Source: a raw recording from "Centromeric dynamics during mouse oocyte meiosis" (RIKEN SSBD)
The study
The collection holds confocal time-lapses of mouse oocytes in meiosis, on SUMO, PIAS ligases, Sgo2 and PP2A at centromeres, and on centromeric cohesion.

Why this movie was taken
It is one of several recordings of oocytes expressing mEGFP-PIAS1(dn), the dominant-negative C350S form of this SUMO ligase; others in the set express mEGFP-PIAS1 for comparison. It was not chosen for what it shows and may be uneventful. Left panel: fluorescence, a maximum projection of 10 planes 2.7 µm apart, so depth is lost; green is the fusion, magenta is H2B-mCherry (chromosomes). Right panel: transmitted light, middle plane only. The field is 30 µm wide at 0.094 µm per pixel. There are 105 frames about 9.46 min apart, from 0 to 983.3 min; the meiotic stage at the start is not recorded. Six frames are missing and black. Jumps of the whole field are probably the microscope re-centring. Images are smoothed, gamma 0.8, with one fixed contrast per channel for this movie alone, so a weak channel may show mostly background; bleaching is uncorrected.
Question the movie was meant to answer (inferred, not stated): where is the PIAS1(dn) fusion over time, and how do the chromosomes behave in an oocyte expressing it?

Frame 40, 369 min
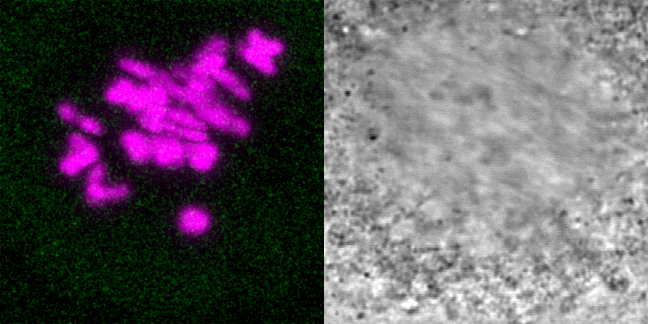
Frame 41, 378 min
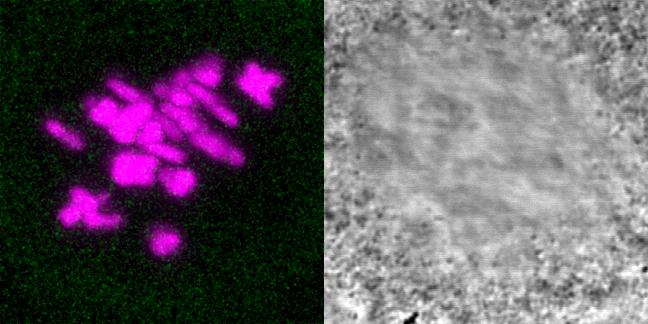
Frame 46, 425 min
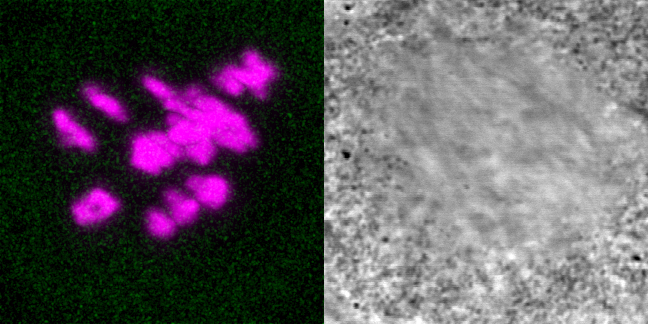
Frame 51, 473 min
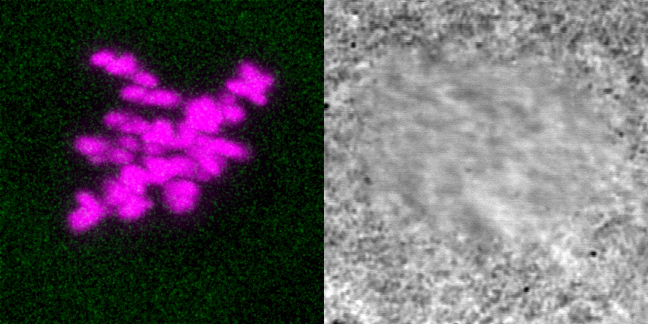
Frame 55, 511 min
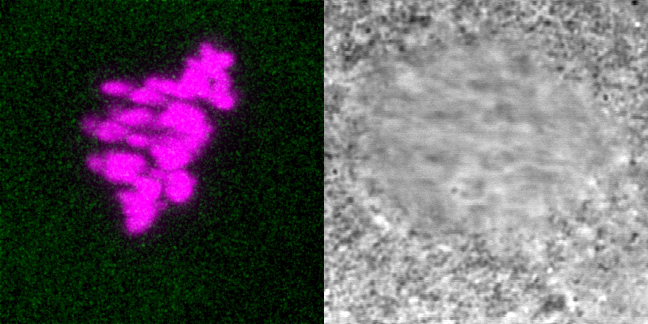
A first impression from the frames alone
About ten hours of bipolar-looking tension without a plate or anaphase, with congression repeatedly gained and lost. Seen: parallel bivalents by 369 min; depth along the axis about 15 µm (388-397 min), 17-18 (425), 14 (511), 13-14 (681), 18 (747), 16-17 (945) and 14 (983), with no two full sets at any time. Strays return after 425 and 945 min. Established: unattached or unstable kinetochores keep the checkpoint on and separase off. Inference: the oocyte sits in a cycle of attaching, over-correcting and releasing, not in a failure to build a spindle or to move chromosomes. Two other PIAS1(dn) oocytes divided, so the cause may be expression level, imaging damage or this oocyte itself.

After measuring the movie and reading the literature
Egg cell stalls in first division, loosely aligned
One mouse egg cell making a disabled SUMO enzyme kept its paired chromosomes loosely lined up for about ten hours without dividing, but three sister cells with the same enzyme divided, two cells with the normal enzyme did not, and a repeating loss and regain of alignment was not shown.

This oocyte does stall. Its nucleus breaks down at 76 min. By about 369 min the bivalents lie parallel on a fibrous bipolar-looking spindle, and until 983 min every readable frame holds one chromosome set. It therefore stays in the first division for at least 15.1 h, ten of them after alignment along an axis. The three other PIAS1(dn) oocytes I opened divide about 6.5-7.5 h after breakdown.

The stall cannot be credited to the dominant-negative enzyme. Three of four dn oocytes divide, and both wild-type PIAS1 oocytes opened fail to divide by 983 min. Without uninjected oocytes the cause could be injection, imaging, oocyte quality or excess PIAS1. L30 was unusual from the start: its chromosomes stayed clumped until about 290 min while those of the five others had spread.

Repeated gain and loss of congression is not shown. Set depth along the spindle ranges over 12-18 µm, and the pattern survives changes of threshold. There is one clear gain: between 425 and 511 min outlying bivalents join the set and depth falls to about 12 µm. Depth is then steady for over three hours. One later rise, at 719-738 min, is followed by slow partial recovery. That rise could be a projection effect: the spindle is rotating, the silhouette grows and the clear zone shortens, as in L5 when its bivalents come to be seen end-on. But bivalents in L30 hardly shorten, which speaks against tilt, and that test also missed L5, so it settles nothing. In L10, real loss of a bivalent takes depth to 23 µm with the zone still long. I leave the L30 rise undecided. Single bivalents do make excursions, such as the ring-shaped one at 813-841 min.

Tension, attachment and checkpoint activity are inferred; nothing labels kinetochores, microtubules or Mad proteins. Lack of a plate is weak evidence for cause: L27 divided from a broad projected set, and PMC5665484 states that several misaligned bivalents do not delay meiosis I.

The phenotype is familiar. PMC3937256 reports mouse oocytes with mutant Aurora C arrested in metaphase I, with chromosomes oscillating between nearly aligned and misaligned. SUMO links to alignment are reported in mouse and worm oocytes. The likely source, Ding et al. 2018, was identified only from a citation, so I cannot say what its Figure S2C plots. I judge this an ordinary metaphase-I arrest of one oocyte.

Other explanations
1. Spindle tilt makes the later depth rise (about 50%). For: rotation, larger area, shorter clear zone. In L5, where bivalents end up seen end-on and the zone shrinks to about 14 µm, the same measure rises from about 10 to 16 µm (depth-area rho 0.94, depth-zone -0.62). In L10 a bivalent visibly leaves the set and depth reaches 23 µm with the zone still about 26-31 µm. Against: little foreshortening (a test that also missed L5); weak depth-zone rho in L30 (-0.28); real spindle shortening looks alike in one plane.

2. A true loss of alignment at f77-83 with partial recovery (about 45%). Even so it is one loss, not a repeating cycle.

3. PIAS1(dn) dose effect, L30 highest (10%). Not testable: contrast is set per movie. Displayed nuclear green is similar in the four dn oocytes (154-194) but separately scaled.

4. Imaging damage, injection stress or poor oocyte quality (35%, overlapping the main explanation). For: undivided oocytes in both groups; early clumping. Against: three oocytes filmed in the same format divided.

5. A plate is required for anaphase (10%). Against: L27 divided from a broad projected set of about 12-16 µm, though tilt could hide a plate.

6. DNA damage engaging the checkpoint without loss of tension (10%), as in PMC5665484. Against: L30 is visibly misaligned.

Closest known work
Nearest, opened: PMC3937256 (passages). Mouse oocytes expressing the AURKC-LA mutant mostly arrest at metaphase I (about 60% extrude no polar body), and live imaging shows chromosomes that 'oscillated between nearly aligned and misaligned for the duration of the imaging'. Progression did not depend on expression level. Same: arrest and the alignment phenotype claimed here. Different: perturbation, and one oocyte here without a clear repeat. Left as new: only that one oocyte with PIAS1(dn) looks similar.

PMC11496499 (opened): Aurora-B SUMO-site mutants reduce polar body extrusion and disturb alignment; its introduction cites SUMO-1 loss disrupting attachments in mouse metaphase I. Different: Aurora-B mutants, not PIAS1.

PMC5222697 (opened): loss of the PIAS ligase GEI-17 impairs congression in C. elegans oocytes. Same enzyme family, different animal.

PMC5665484 (opened): checkpoint arrest in mouse meiosis I without loss of tension or attachment; states that several misaligned bivalents have no impact on timing of meiosis I.

PMC9194678 (opened): used only to identify the source paper.

PMC4768169, PMC9947007, PMC8586017, PMC12457643: abstracts only. The first three report MI arrest with misaligned chromosomes after other perturbations; the fourth, biorientation under reduced KIF11.

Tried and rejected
Reading every depth change as congression: rejected, because the same number rises as the L5 spindle appears to turn end-on. Bivalent foreshortening as a tilt test: tried, and it failed to detect the L5 case, so it is uninformative. Transmitted-light axis instead of H2B axis: similar depths. Three fixed thresholds instead of Otsu: same pattern. Comparing fusion level between oocytes: rejected, contrast is per movie. Anaphase hidden in black frames: every gap is one frame and the next shows one set. True spindle length: only a rough clear-zone estimate from one plane.

